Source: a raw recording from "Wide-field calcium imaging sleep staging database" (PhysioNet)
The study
The collection holds wide-field GCaMP recordings of 12 mice at 16.81 Hz, divided into 10 s epochs that the authors scored as wake, NREM sleep, REM sleep or artefact.

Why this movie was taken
It is one minute of one recording of mouse Ms2, one of many in the database. The minute was picked to hold a change of state if there was one, not for what it shows, so it may be uneventful. The authors scored all six 10 s epochs as awake. No stimulus or treatment is mentioned. The single grey panel shows the whole dorsal cortex, front apparently up; outside the brain is black. Brightness reports the GCaMP calcium signal as processed by the authors: mid-grey is baseline, white +1.2%, black -1.2%, with one contrast for the whole movie. The 504 frames cover 0 to 60 s (about 0.12 s apart), each the mean of 2, enlarged 4-fold. Scale not recorded. Single cells are not resolved. The whole-brain mean appears to have been removed, so shared slow waves are hidden and regions can look opposed.

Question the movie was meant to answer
How does the calcium signal vary over the dorsal cortex during this minute, where and when, and does its pattern change?

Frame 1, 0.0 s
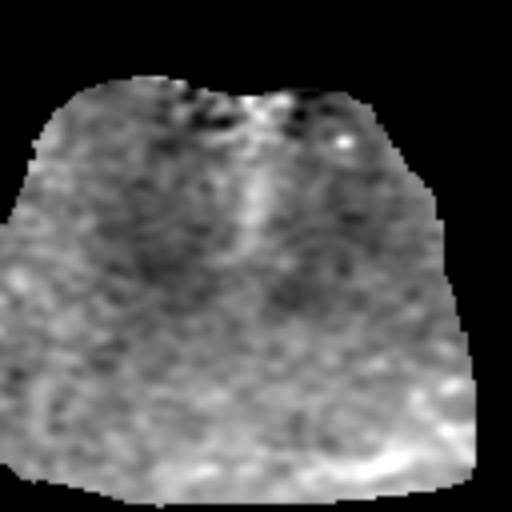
The dorsal cortex of an awake mouse is being filmed as a mosaic of connected areas: frontal and motor cortex toward the nose, somatosensory cortex in the middle and out to the sides, retrosplenial cortex along the posterior midline and visual cortex at the back. When neurons fire, calcium enters through voltage-gated channels and synaptic receptors, and GCaMP brightens on binding it. Each point pools many cell bodies and much neuropil, probably mostly of excitatory neurons, smoothed over some hundreds of milliseconds. In other wide-field work, callosal fibres and shared thalamic and neuromodulatory input make matching areas of the two hemispheres rise and fall together; wakefulness favours patchy, regional activity, and NREM sleep large slow waves. This minute tests how such patterns shift without an imposed stimulus.

At the start, calcium is modestly uneven. Both hemispheres sit below the brain-wide mean in a roughly paired central territory, probably motor and medial somatosensory cortex, while posterior cortex is above it, most strongly along one side's rear margin. That fits relatively quiet sensorimotor areas, but with the mean removed, the opposition is only relative. The narrow midline streak and the mottled frontal edge may reflect the sagittal sinus, vessels or slight movement rather than firing.

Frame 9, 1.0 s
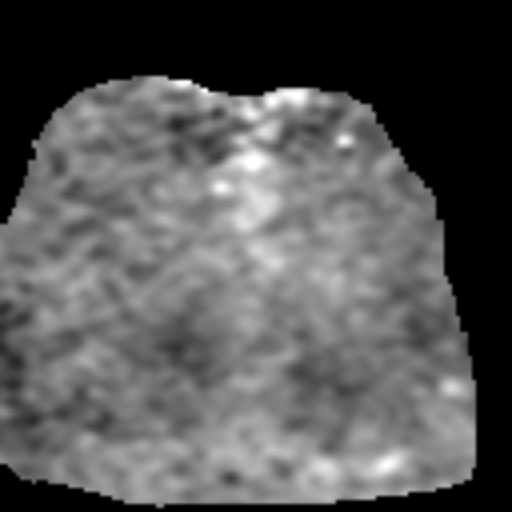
The sensorimotor cortex loses its relative quiet within about a second, and the low-calcium territory ends up farther back. The central trough lifts first in the hemisphere with the bright rear margin, by about 0.5 s. It lingers on the other side until about 0.6 s, and by 1.0 s both hemispheres have weaker, roughly paired low patches, probably in medial parietal cortex and the front of visual cortex. Excitatory drive probably recovers in the sensorimotor areas while posterior areas lose some, as thalamic and callosal input shifts. A travelling wave is possible, but separate areas changing in turn, or mean removal exaggerating the posterior fall, would look similar.

The midline streak changes in outline but stays about as strong, near 0.6% above the mean, from 0.4 to 1.0 s while the areas beside it swing, which suits sinus blood or motion better than a cortical response. The thin arc on the rear margin stays in place but dims to less than half its starting level. A vessel there remains likely, which weakens its earlier reading as strong posterior activity, though some of its fall may follow the posterior cortex around it.

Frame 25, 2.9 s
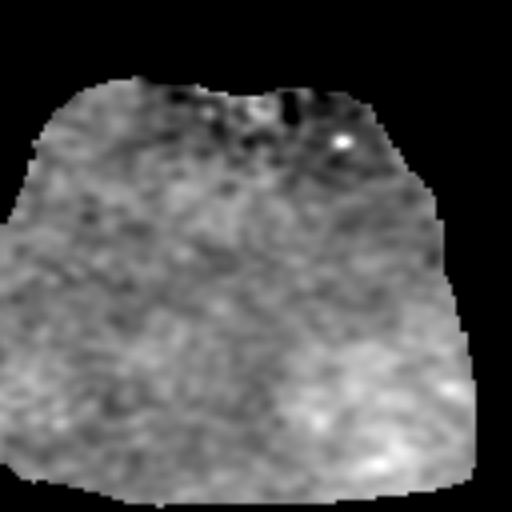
The sensorimotor areas go from recovery to a brief joint activation, then posterior cortex on one side takes over. Calcium rises first in the hemisphere with the bright rear margin, by 1.3 s, and by 1.6 s paired patches span motor and medial somatosensory cortex on both sides while posterior cortex is relatively low. Callosal coupling and shared thalamic drive could recruit the two sides nearly together. In other awake mice such bursts often accompany whisking or limb movement, but behaviour is not shown here.

The sensorimotor signal fades gradually to near baseline by 2.5–2.9 s, probably as firing subsides and calcium is cleared. Meanwhile, visual and neighbouring lateral cortex of the leading hemisphere brightens, clearly by 2.5 s, and stays high; the other side's rise is weaker and more lateral. This breadth suggests real cortical activity around the suspected vessel arc. The rise begins in place rather than as a front sweeping back, favouring a switch between areas over a travelling wave, though mean removal may exaggerate the exchange.

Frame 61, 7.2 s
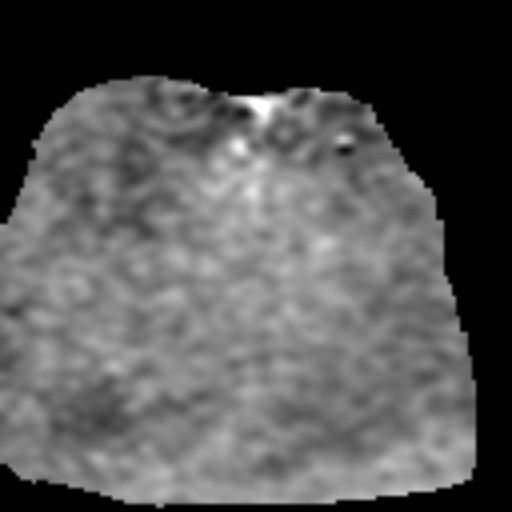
Posterior cortex holds its activation for about two seconds, and the other hemisphere then joins. The leading side's visual and parietal cortex stays high through 4.3 s as medial parietal cortex opposite brightens, and by 5.0 s most of the posterior cortex is above the mean. Sustained thalamic or recurrent cortical drive, shared through the callosum, could do this. Meanwhile low calcium, first frontal on the leading side, gives way at 5.0 s to paired troughs in sensorimotor cortex, resembling the opening pattern, though mean removal may deepen them.

The posterior rise collapses by 5.7 s, while the troughs fade more slowly. By 7.2 s medial motor and somatosensory cortex are mildly raised, and visual areas have low patches, stronger opposite the leading side. The front-to-back exchange has thus recurred, but two instances do not establish a rhythm.

The rear arc outlasts the surrounding activity, supporting a vessel; the frontal spot's new bright-dark pairing suggests slight movement, so the midline frontal flare is doubtful as firing.

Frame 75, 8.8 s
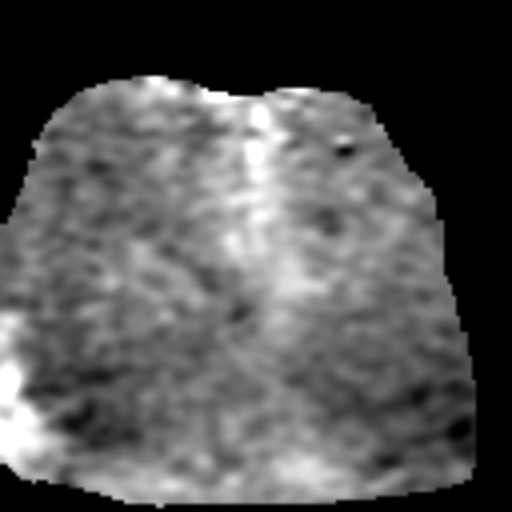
The sensorimotor cortex keeps the mild activity seen at 7.2 s for a little longer, and most areas draw toward the mean by about 8.0 s. Medial motor and somatosensory areas stay about 0.2% above the mean on both sides at 7.3–7.6 s, then motor cortex falls to baseline while the leading side's somatosensory patch lingers. At 8.2 s the paired patches reappear at similar strength as visual areas fall on both sides, but they largely vanish in the next tenth of a second. So brief a return is weak evidence of a new activation, and fast pulsation or slight motion could contribute. The visual fall lasts: both sides deepen to nearly -0.5% by 8.8 s. Reduced drive is plausible, though mean removal and the changes below could exaggerate it.

A different event begins at about 8.5 s. The frontal midline brightens, and by 8.8 s the band widens and reaches backward. Medial motor and cingulate neurons may contribute, as they often do around movement in other awake mice. But the opposite side's rear lateral margin brightens from 8.5 s and saturates by 8.7 s, sharp-edged and unpaired, making brain movement or a blood-volume change likely.

The rear arc dims quickly at the same moment, so it is not a constant vessel signal, though vessel-related changes remain possible.

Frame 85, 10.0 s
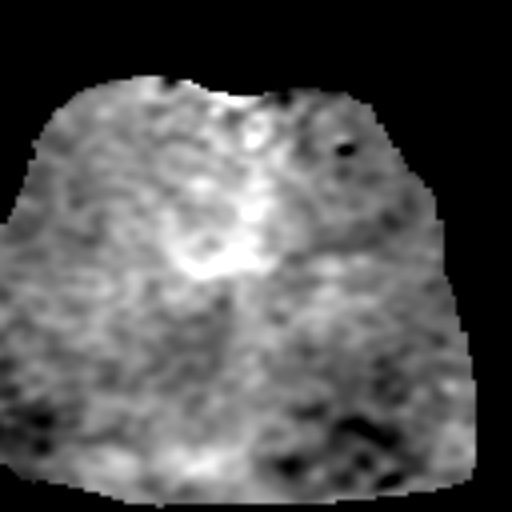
The cortex probably moved under the skull during this second, so the largest changes are weak evidence of firing. The rear lateral margin opposite the leading side stays saturated until 9.5 s, when the leading side's rear arc reaches its lowest. The margin then relaxes almost fully by 9.8 s and turns dark at 10.0 s, whereas the arc recovers only partly, from about -0.9% to -0.5%. Opposite, then reversing, changes at two edges suit a sideways shift or tilt, or blood-volume change, better than excitation of paired visual and auditory areas. Their unequal recovery means that displacement alone may not explain both. The arc is thus probably a vessel or tissue edge sensitive to displacement.

The frontal midline band fades more gradually and has weakened by 9.8 s. Leading-side visual cortex does not return with it: the area stays about 0.4–0.6% below the mean throughout, with a broad extent that leaves reduced firing possible. Motor and somatosensory cortex opposite the leading side begins a mild climb at 9.7 s, then brightens abruptly between 9.9 and 10.0 s in a medial patch that merges with the midline band. Synchronous firing, perhaps with limb movement, could raise calcium this fast; its sharp rear edge and the renewed margin changes leave motion possible.

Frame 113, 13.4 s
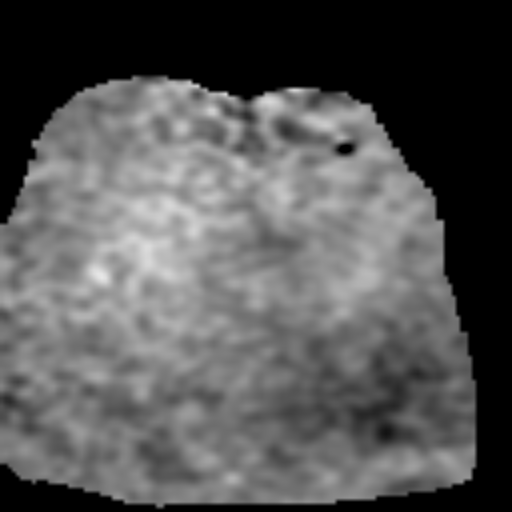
The sensorimotor cortex opposite the leading side stays active after the abrupt burst, while the site of activity broadens. The sharp medial patch weakens by 10.6 s, and by 11.1 s a broader rise lies more laterally in the same hemisphere, reaching farther outward at 11.7 s. Motor cortex there peaks near 0.7% at 10.9 s and is still close to 0.5% at 13.4 s. So smooth and sustained a rise suits continued firing better than displacement, so at least part of the burst at 10.0 s was probably neural. One-sided activation could reflect movement or touch of the opposite limb or whiskers, but behaviour is not shown. The leading side joins only mildly, at about 0.3% from 12.3 to 12.8 s, perhaps through callosal or shared thalamic drive, and its rise has faded to about half by 13.4 s.

Leading-side visual cortex and the parietal areas next to it form a broad trough by 10.6 s. The visual part then holds almost steady, at -0.5 to -0.6%, through 13.4 s. Reduced firing is plausible, but slow blood-volume change or mean removal could prolong it. The opposite rear lateral margin recovers only after 12.3 s, suggesting slow vascular or positional settling rather than instant return.

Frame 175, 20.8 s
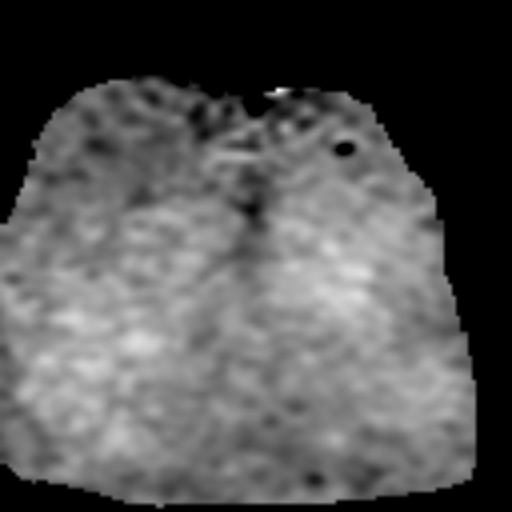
The cortex keeps its long front-to-back opposition, makes it more bilateral, then slowly reverses it. Sensorimotor cortex opposite the leading side is still raised from the burst at 10.0 s, and leading-side visual cortex is still about 0.5–0.6% low. By 14.4–14.9 s the leading side's frontal and motor areas rise as well. By 15.9 s the posterior lows are paired, though the leading side's is over twice as deep, and a raised somatosensory band crosses the midline, strongest just ahead of that trough. The added pairing favours shared thalamic or callosal drive over a purely one-sided displacement, though mean removal still links the two poles. A trough this steady could also include slow blood-volume change.

The leading-side trough halves between about 16.5 and 17.5 s, ending an episode of roughly eight seconds. From 18.3 to 19.6 s only mild differences remain, with sensorimotor cortex opposite the leading side still slightly high. By 20.8 s frontal cortex is low, mainly opposite the leading side, while somatosensory and parietal areas are raised on both sides, reaching lateral visual cortex opposite. Drive has probably moved backward, but slow blood-volume change could contribute. The midline low extending back from the front after 18.3 s follows the sagittal sinus, suggesting a vascular or motion change.

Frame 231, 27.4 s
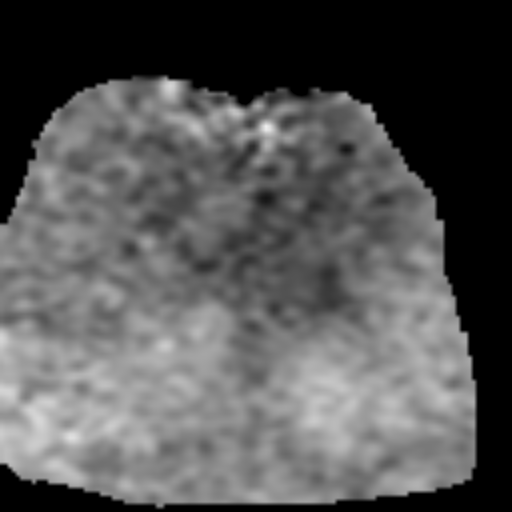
The cortex drifts through alternating regional activity for about five seconds, then returns to the posterior-high state. By 21.8 s the raised territory has moved forward again into sensorimotor cortex, so the backward shift at 20.8 s was brief. Posterior areas are mildly favoured at 23.0 s. Motor cortex then activates from 24.2 to 24.8 s, more strongly opposite the leading side, as leading-side visual cortex dips. At 25.3–25.6 s paired patches brighten in lateral visual cortex on both sides, about 0.3% above the mean, while medial motor areas stay mildly raised. Matching visual areas rising together suit shared thalamic or callosal drive. By 26.4 s most of the cortex lies near the mean. That flatness means regional differences are small, not that neurons are silent, because shared activity is hidden.

From 26.4 to 27.4 s, motor and medial somatosensory cortex falls on both sides, deepest on the leading side, while parietal and visual areas rise bilaterally. This resembles the troughs at the opening and at 5.0 s. The fall develops over the second but fluctuates within tenths of a second, shallow at 27.3 s and deep at 27.4 s, and the midline vessel dips with it, so pulsation or slight motion may add to a slower change in drive. The trough spreads well beyond the sinus, so a purely vascular origin is less likely, and sensorimotor firing is probably subsiding.

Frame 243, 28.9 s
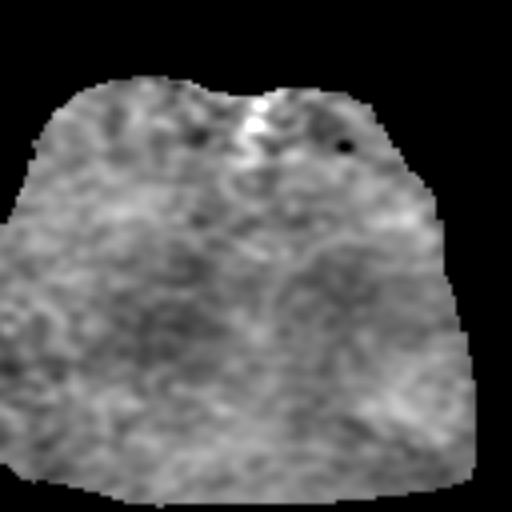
The sensorimotor cortex recovers from the front, while in the hemisphere opposite the leading side its low-calcium territory moves back into parietal cortex. The trough fluctuates from one tenth of a second to the next, weaker at 27.7 and 28.4 s and deep at 27.8–27.9, 28.3 and 28.5 s, so the relative quiet does not lift steadily. The midline vessel often dips in step, so pulsation or slight movement may contribute to the fastest swings. From about 28.6 s motor and lateral frontal areas rise toward or above the mean. By 28.9 s roughly paired lows remain, stronger and farther back opposite the leading side, and the posterior rise has shrunk mostly to leading-side lateral visual cortex.

This partly repeats the backward shift of the opening second. Drive probably returns to motor areas first while parietal firing subsides opposite; on the leading side the low mainly shrinks with little backward movement, so the hemispheres are only loosely paired. A slow wave travelling backward is possible on one side, but the lows change unevenly in place, and mean removal may exaggerate the exchange.

The frontal midline stays bright and irregular while a fixed dark spot beside it deepens, then partly relaxes, suggesting vessels or slight movement rather than firing.

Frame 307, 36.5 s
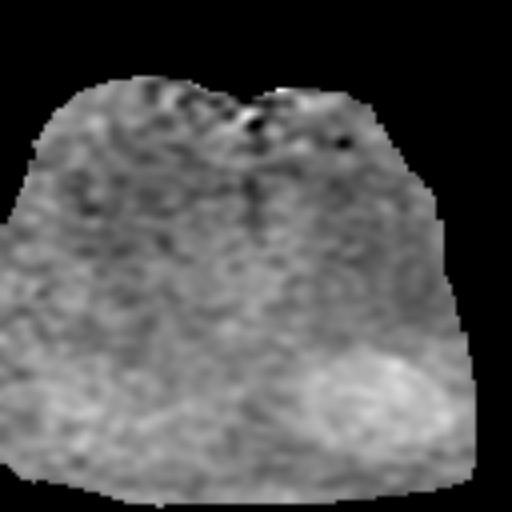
The cortex completes its return to frontal-motor activity, passes through weaker differences, then shows two local activations on the leading side. By 30.2 s motor and neighbouring somatosensory areas are raised on both sides, and by 31.4 s the motor patches are well paired, as callosal or shared thalamic drive would produce. From 32.1 s a mild low remains in leading-side somatosensory and parietal cortex, and most differences have faded by 33.5 s.

At 34.0 s frontal-motor cortex rises on the leading side only. Within half a second the activity centres in somatosensory cortex of that hemisphere, reaching about 0.6% above the mean at 34.5 s and touching parietal cortex, while frontal areas fall back. The matching opposite area rises to only about 0.1%. By 34.8 s visual cortex on the same side is mildly raised, and the somatosensory patch has faded by 35.2 s. Its smooth outline, and its shift from area to area within one hemisphere, favour local neural recruitment over motion. Touch or movement of the opposite body side could drive it, but behaviour is not shown.

Between 36.0 and 36.5 s, leading-side visual cortex brightens as a smooth oval, while the opposite side rises weakly and frontal and lateral sensorimotor areas fall. Visual input or spontaneous thalamocortical activity could drive it, though mean removal may deepen the anterior lows.

The narrow midline low probably reflects sinus blood volume or motion.

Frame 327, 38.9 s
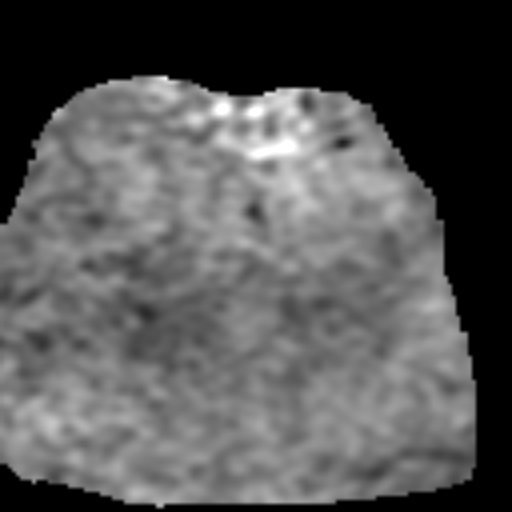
The visual activation first strengthens and becomes two-sided, then the cortex repeats the backward passage of quiet seen in the opening second. Leading-side visual cortex peaks near 0.7% at 36.7 s, with the opposite side reaching about half that, and frontal and motor areas fall below the mean on both sides at the same time. The leading-side peak fades by 37.3 s, probably as local firing subsides and calcium is cleared, but a milder visual rise continues on both sides. The frontal-motor low deepens at 37.5–37.7 s. The low then occupies somatosensory cortex at 38.1 s, deepens in its medial part on the leading side at 38.5 s, and lies mainly in parietal cortex opposite at 38.9 s. Motor areas recover behind it, leading side first.

The low retreats through both hemispheres, covering roughly a third of the cortex's length in about 1.7 s opposite the leading side. This more orderly sequence makes a travelling wave more plausible than I allowed earlier, perhaps carried by corticocortical links or staggered thalamic drive. In anaesthetised mice, front-to-back delta waves cross the cortex in about 0.16 s (PMC5648115), far faster, so this is probably a different process. Areas changing in turn could still look alike, and mean removal may exaggerate the posterior rise.

The frontal midline flare stays irregular and the leading-side rear arc darkens again, more consistent with vessels or slight motion than firing.

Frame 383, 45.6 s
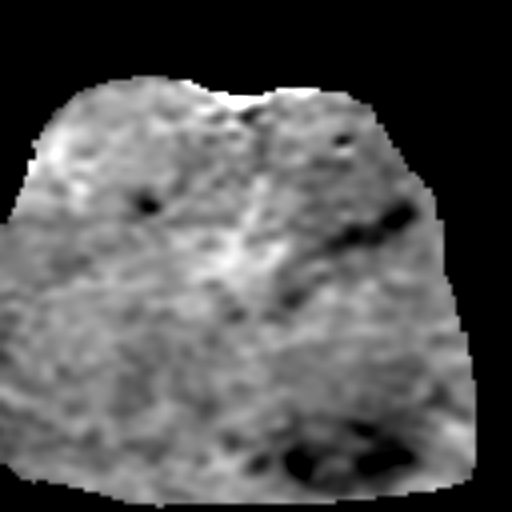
The cortex completes the recovery begun at 38.9 s and passes once more through front-to-back opposition, then is abruptly disrupted, probably by movement. Parietal lows weaken by 41.2 s, and most areas are near the mean at 42.2 s. By 43.3 s medial motor and somatosensory cortex is raised on both sides while parietal and visual areas fall, more on the leading side. This again suits shared thalamic or callosal drive, though mean removal may exaggerate it, and the pattern has weakened by 44.5 s.

The disruption starts at 45.0 s, when a sharp low band cuts obliquely across leading-side frontal and somatosensory cortex; a dark patch by the rear arc follows a tenth of a second later. Both nearly vanish by 45.3 s, and at 45.6 s they return together, stronger, as the opposite frontal margin brightens. Narrow, unpaired changes that come and go within tenths of a second resemble the 8.5–10.0 s episode and suit repeated vessel displacement better than silenced neurons. The fixed frontal spot has had a bright-dark pairing since about 43 s, suggesting slight displacement even earlier. The medial rise across the midline, also present at 45.0 s, could include movement-related sensorimotor firing, but its neural share cannot be separated here.

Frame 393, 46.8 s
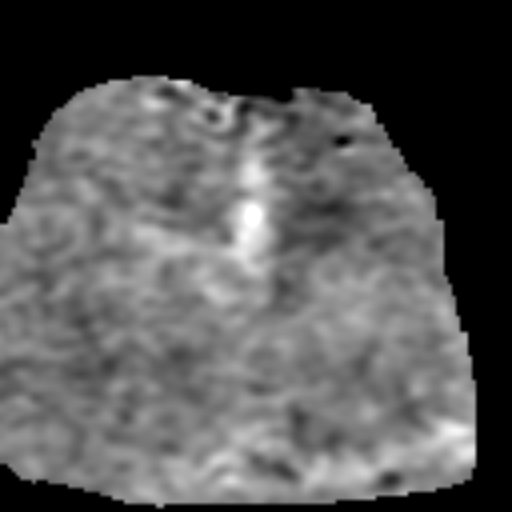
The cortex probably keeps shifting under the skull for most of this second, then begins to settle. The oblique low band and the low around the leading side's rear arc almost vanish at 45.8 s and are back, in altered form, by 45.9 s. GCaMP and blood volume should change more slowly than that, so repeated displacement is likelier than neurons falling silent and recovering. The rear lows deepen again at 46.2 s and largely relax by 46.5 s.

The medial rise saturates across the midline at 45.9 s, then narrows until mainly a midline streak remains at 46.8 s. At 46.5 s its side arm runs beside a thin low, as a displaced vessel edge would. This points to the sagittal sinus and its tributaries, and weakens my suggestion that the medial rise at 45.6 s included sensorimotor firing. A fainter, broader rise in somatosensory cortex on both sides from 45.9 s, mostly faded by 46.8 s, could still be movement-related activity.

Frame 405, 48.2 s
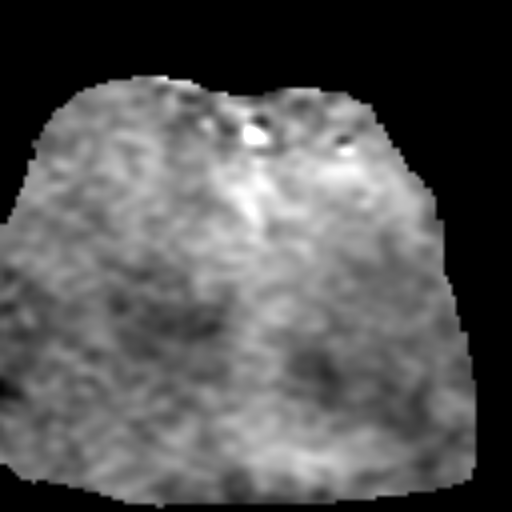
The cortex emerges from the probable movement episode into a front-to-back opposition, with regional activity again becoming readable. Until about 47.7 s the strongest signal remains the narrow midline streak, which bends at 47.0 s and straightens by 47.2 s, more like a shifting sinus and tributary than recruited neurons. The bright rear lateral margin also fades by 47.2 s, as settling tissue would.

Parietal cortex opposite the fixed frontal spot falls by 47.5 s. By 48.0 s both hemispheres have parietal lows, and by 48.2 s a smoother rise covers frontal and motor cortex, stronger on the spot's side. The midline streak stays about as bright as before, but the cortex beside it catches up, so the streak stands out less. A rise that widens well beyond the sinus is more likely to be firing than the streak itself. Renewed frontal-motor drive with reduced parietal firing probably contributes, though mean removal may deepen the lows. A band along the posterior midline stays raised, possibly retrosplenial activity or sinus blood volume. The spot keeps its bright-dark pairing, so residual displacement still makes the frontal midline flare unreliable.

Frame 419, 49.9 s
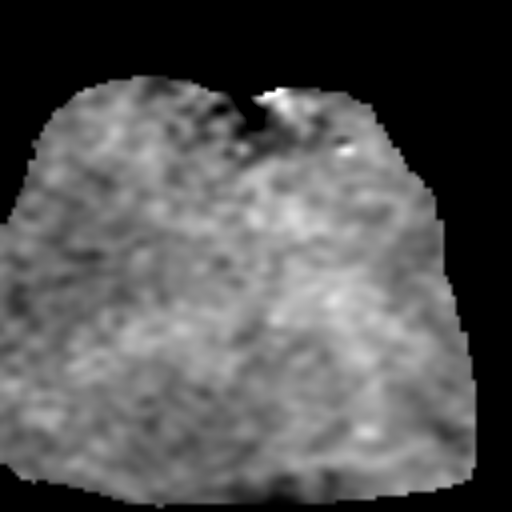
The frontal-motor cortex builds its activation into a broad bilateral one, then loses it as the balance moves back to somatosensory and parietal areas. From 48.4 to 49.0 s the rise widens well beyond the midline streak, peaking near the fixed spot. By 49.3 s it is better paired, while parietal and visual areas stay low, more so opposite the spot. This smooth spread favours sustained shared thalamic or callosal drive over displacement, though the saturated patch touching the spot is doubtful.

The exchange from 49.3 to 49.9 s is faster. Frontal signal fades, the raised area on the spot's side extends backward by 49.6 s, and at 49.9 s both hemispheres show a parietal band where the lows had been. A backward-travelling rise is plausible on the spot's side, but the opposite band appears in place, so staggered recruitment fits too, and mean removal may exaggerate the swap.

The sharp low at the frontal midline by 49.9 s suggests sinus or motion changes, not silenced neurons.

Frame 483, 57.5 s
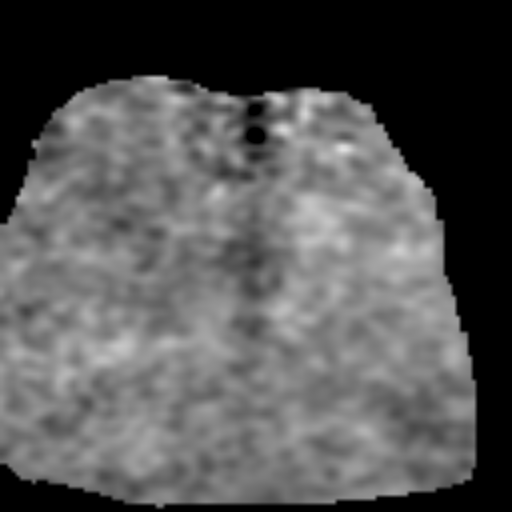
The somatosensory cortex builds another activation, led by the fixed spot's hemisphere, and that side stays favoured until the end of this stretch. The parietal band seen at 49.9 s has faded by 51.2 s, and most areas lie near the mean at 51.9 s. From about 52.4 s motor and medial somatosensory cortex on the spot's side rises mildly, with weaker opposite signal by 53.7 s. At 54.0–54.4 s that side brightens strongly, from motor into medial somatosensory cortex, to about 0.6% above the mean, while the matching opposite area reaches only about 0.2%. By 55.0 s the rise is milder, farther back and better paired, reaching parietal cortex on both sides. Local recruitment, perhaps by touch or movement of the opposite body side, probably starts the event, with callosal or shared thalamic drive pairing it later. The backward shift could be spread or staggered recruitment.

The rise subsides by 55.9 s, but motor, somatosensory and parietal cortex on the spot's side is raised again by 56.6–57.4 s, at about 0.3%, with the opposite sensorimotor areas near the mean. At 57.5 s the other side shows mainly a mild parietal band, so pairing is loose.

A narrow midline low, present from 53.7 s, follows the sagittal sinus. A thin oblique low joins the frontal midline at 56.2 s, as a tributary vein would, favouring blood-volume change or slight motion over inhibition. No lasting change of cortical pattern is evident.

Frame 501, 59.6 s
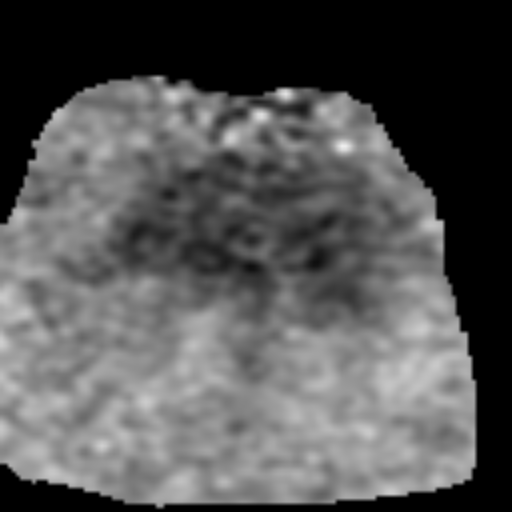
The sensorimotor cortex ends the minute in another bilateral trough, the low-motor state seen at the opening, 5.0 s and 27.4 s. Parietal cortex rises on both sides at 57.9 s, but this nearly flattens by 58.2 s. At 58.6 s lateral visual areas show paired lows, which lift over about 0.7 s as parietal patches pair again at 58.9 s and then fade. Frontal-motor cortex starts falling around 58.9 s, and by 59.6 s the low has deepened and spread back and outward through medial somatosensory cortex, leaving most posterior areas mildly raised.

Shared thalamic or neuromodulatory input probably withdraws drive from both sensorimotor areas together, though mean removal may exaggerate the posterior rise. The trough's breadth across the midline, while the frontal spot stays steady, favours reduced firing over sinus or motion effects. Its backward growth fits the earlier travelling sequences, but the low has not reached parietal cortex. The pattern keeps recurring, but a front-to-back opposition alone does not tell wake from sleep, so it neither confirms nor questions the scored wakefulness.

